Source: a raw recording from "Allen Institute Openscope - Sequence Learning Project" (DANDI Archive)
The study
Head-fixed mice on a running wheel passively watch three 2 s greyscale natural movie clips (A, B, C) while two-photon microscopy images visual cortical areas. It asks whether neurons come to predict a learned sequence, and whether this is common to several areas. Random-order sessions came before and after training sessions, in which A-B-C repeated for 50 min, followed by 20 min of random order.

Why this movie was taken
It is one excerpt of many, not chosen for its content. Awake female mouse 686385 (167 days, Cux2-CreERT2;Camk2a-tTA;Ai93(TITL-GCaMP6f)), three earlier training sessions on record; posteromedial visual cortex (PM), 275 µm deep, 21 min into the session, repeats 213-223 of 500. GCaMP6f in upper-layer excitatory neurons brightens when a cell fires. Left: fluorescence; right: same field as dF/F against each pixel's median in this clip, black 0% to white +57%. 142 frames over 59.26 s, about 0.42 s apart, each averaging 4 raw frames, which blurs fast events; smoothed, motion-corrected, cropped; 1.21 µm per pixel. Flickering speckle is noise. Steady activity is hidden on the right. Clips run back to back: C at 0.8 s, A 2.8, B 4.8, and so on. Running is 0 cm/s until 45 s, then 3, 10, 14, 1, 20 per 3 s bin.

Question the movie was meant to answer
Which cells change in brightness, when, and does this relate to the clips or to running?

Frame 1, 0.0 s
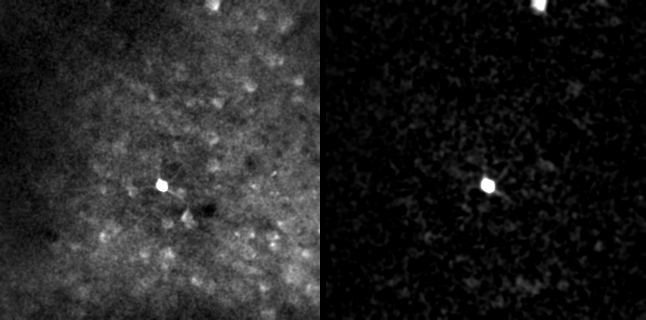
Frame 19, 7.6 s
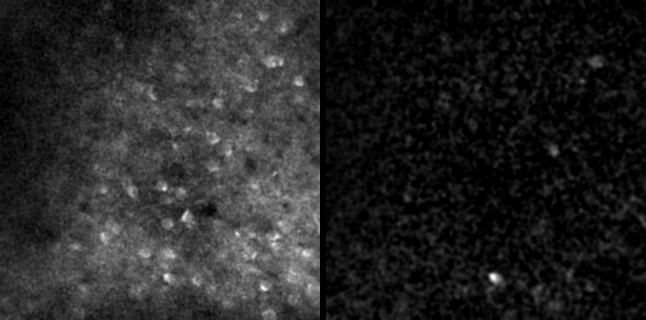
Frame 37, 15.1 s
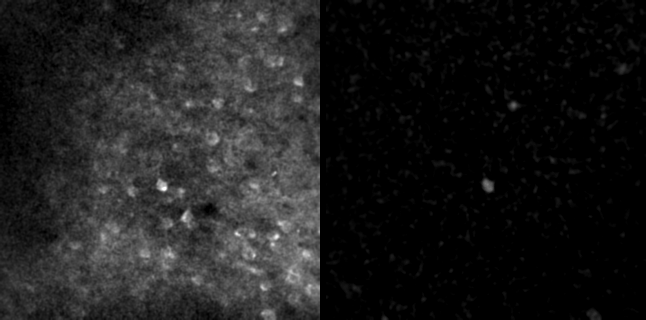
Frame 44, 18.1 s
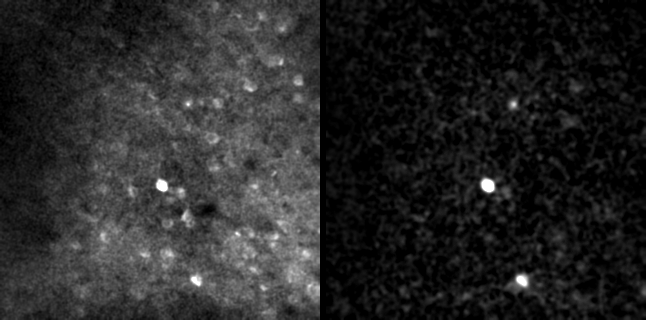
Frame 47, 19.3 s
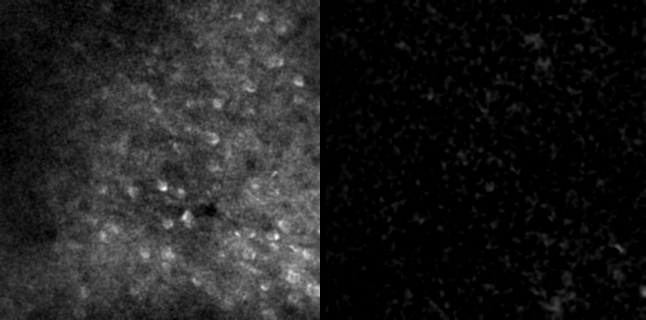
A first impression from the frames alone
A neuron that may have been B-only before training now also fires in C and A, and moves to early A at the end. Seen in frames and notes: strong firing 1.1-1.4 s into B at 0.0, 12.2, 18.1, 24.0 and 42.0 s, but also in C (13.9, 43.7 s) and A (34.0, 51.3-52.1, 57.2-57.6 s). The last two cycles favour the first half of A. From the summary: in a random-order recording before training, the matching site flared in 9 of 11 B clips and 0 of 19 others. If this is the same cell, its tuning broadened after training, and part of its firing now precedes the clip it once preferred. Inference: this could be a backward shift along the learned order (A predicts B), representational drift, or unmasking of other inputs by arousal. Against pure prediction: it also fires in C, and the early-A firing coincides with the running epoch.

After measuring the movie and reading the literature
A clip-preferring mouse neuron fires less selectively later
One mouse visual-cortex cell, probably the same one seen answering only one of three movie clips before training, later also fired in 5 of 20 presentations of the other two clips, but it kept answering its old clip and nothing here shows that it learned to predict.

The test that would decide whether this cell predicts, the random-order block of the same session, is not available, and what can be measured does not favour prediction.

The cell is real, and every event the first reader listed is there. One soma produces all strong events, and frame motion is at most 0.3 px. Before 42 s it rose in 6 of 8 B clips and 2 of 14 others (p=0.008). Over the whole movie it rose in 5 of 20 off-B clips, a count unchanged from a 20% to a 40% threshold.

Two parts of the claim need correcting. It does not move to A: in the last two cycles both B clips still raise it, by about 30%, besides two larger early-A events. Given five hits among eight late clips, two or more of three A clips are expected with a chance of 0.71, and late firing has no locking to the cycle (R=0.07, n=5). And the pre-training count is softer than '9 of 11': 8, 6 or 3 of 11 at 12, 20 or 30%, with six events clear in the images, and 0 of 19 others.

The cell is probably the same across sessions, not certainly. If so, it may have broadened: 5 of 20 against 0 of 19, p=0.047. But eight of those 19 were grey screens; against A and C alone p is about 0.13, and still clips alone give 2 of 14 (p=0.17 against 0 of 19). The cell was also picked for looking interesting.

The session after two trainings argues against a steady learned shift. There the cell ignored all 8 B clips while the mouse was still, then fired in A and B from 45 s, as running began. Its B response came, went and returned. The field's event rate rose 2.5 to 2.9-fold after 42 s in both training movies. State is not the whole cause: C at 13.9 s and A at 34.0 s came while still, the cell's correlation with other cells is 0.08, its late rise in off-B firing is not significant (p=0.13), and 0 of 5 reliable peers broadened.

The best reading, inferred, is ordinary. Movie responses in V1 are episodes with gain that varies over weeks (PMC8397750; PMC8397766, a check, where arousal did not explain the result), and behaviour adds to apparent drift (PMC9481246). Sequence training in V1 gave sparser responses, though also a bias to predictive stimulus-locked activity (PMC10849505). No paper from this dandiset was found.

Averaging four frames blurs onsets by about 0.4 s but does not create these events. The excerpt, ten of 500 repeats, could make a short fluctuation look like a shift. What is left is one cell in one mouse, seen in three one-minute excerpts, cause untested.

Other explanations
Chances are exclusive and sum to 100% with the 60% above.

Backward shift along the learned order, 4%. For: two A events with onsets at +0.3 to +0.4 s in the last two cycles; one at A+0.2 s in other6. Against: B still answered in both last clips; C firing does not fit; no locking after 42 s; two A hits are expected by chance (0.71); all in running. A always precedes B here, so it is not excluded.

Running or arousal alone, 15%. For: field-wide surge; other6 cell silent until 45 s. Against: two off-B events in still periods, correlation 0.08, peers not broadened.

Not the same cell across sessions, 12%. For: crowded site, brighter neighbour 14 px away, different resting brightness. Against: alignment and latency.

Undersampling before training, 8%. For: only 11 A/C clips, 59 s; weaker events there. Against: off-B count in main stays at 5 of 20 even at 40%, and none before training from 10% up.

Motion, neuropil or display artefact, 1%. Spill-over from the neighbour before training: at 17.7 and 19.8 s the neighbour dominates, yet at 18.1 s the site has its own local peak.

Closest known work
Nearest: PMC8397750 (opened, selected passages). Mouse V1 responses to repeated natural movies are sparse episodes, stable in time but unstable in gain over weeks. Same: a B episode at fixed latency whose gain falls and returns. Different: V1, many cells, no trained order. Left as new: one PM cell in a sequence-trained mouse, with added off-clip events; an anecdote.

PMC8397766 (opened, selected passages): V1 movie responses drift, with growing and decaying events; its controls did not find arousal to explain the difference in stability. This counts against giving state the main role.

PMC9481246 (opened, selected passages): behavioural state contributes to apparent drift across visual areas in Allen data. Different: 30 s movie, population analysis.

PMC10849505 (opened, selected passages): four-day ABCD training in V1; sparser responses, activity at an omitted element, bias to predictive stimulus-locked activity. The last point is in favour of learned timing changes; sparser responses are opposite to the broadening here. Different: V1, other stimuli.

PMC4617602 (abstract opening only): human medial temporal neurons fire earlier in a learned image sequence; closest precedent for a backward shift. 

PMC8967903 (abstract opening only): effects of running differ across mouse higher visual areas.

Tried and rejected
My earlier idea that '9 of 11' came from pooling the cell with its neighbour is only one possibility: an 8% threshold on the cell alone also gives 9 of 11, though with one A hit. The ROI scan missed this cell in main (its activity inflates the noise estimate), so its traces use hand-placed masks. Benchmark of ROIs reliable to one clip (rises in at least 4 clips), with three or more off-clip rises: 0 of 5 main, 0 of 9 other4, 2 of 6 other6, 2 of 2 running LM mouse, none usable in the still LM mouse; too few to generalise. Of 12 and 19 ROI pairs between sessions, several strongly B-responsive before training answered B rarely in main (7 of 11 to 1 of 10; 6 of 11 to 1 of 10); some pairs are 3-4.5 px apart and may be wrong. Random block of this session, eye and pupil data: not available.

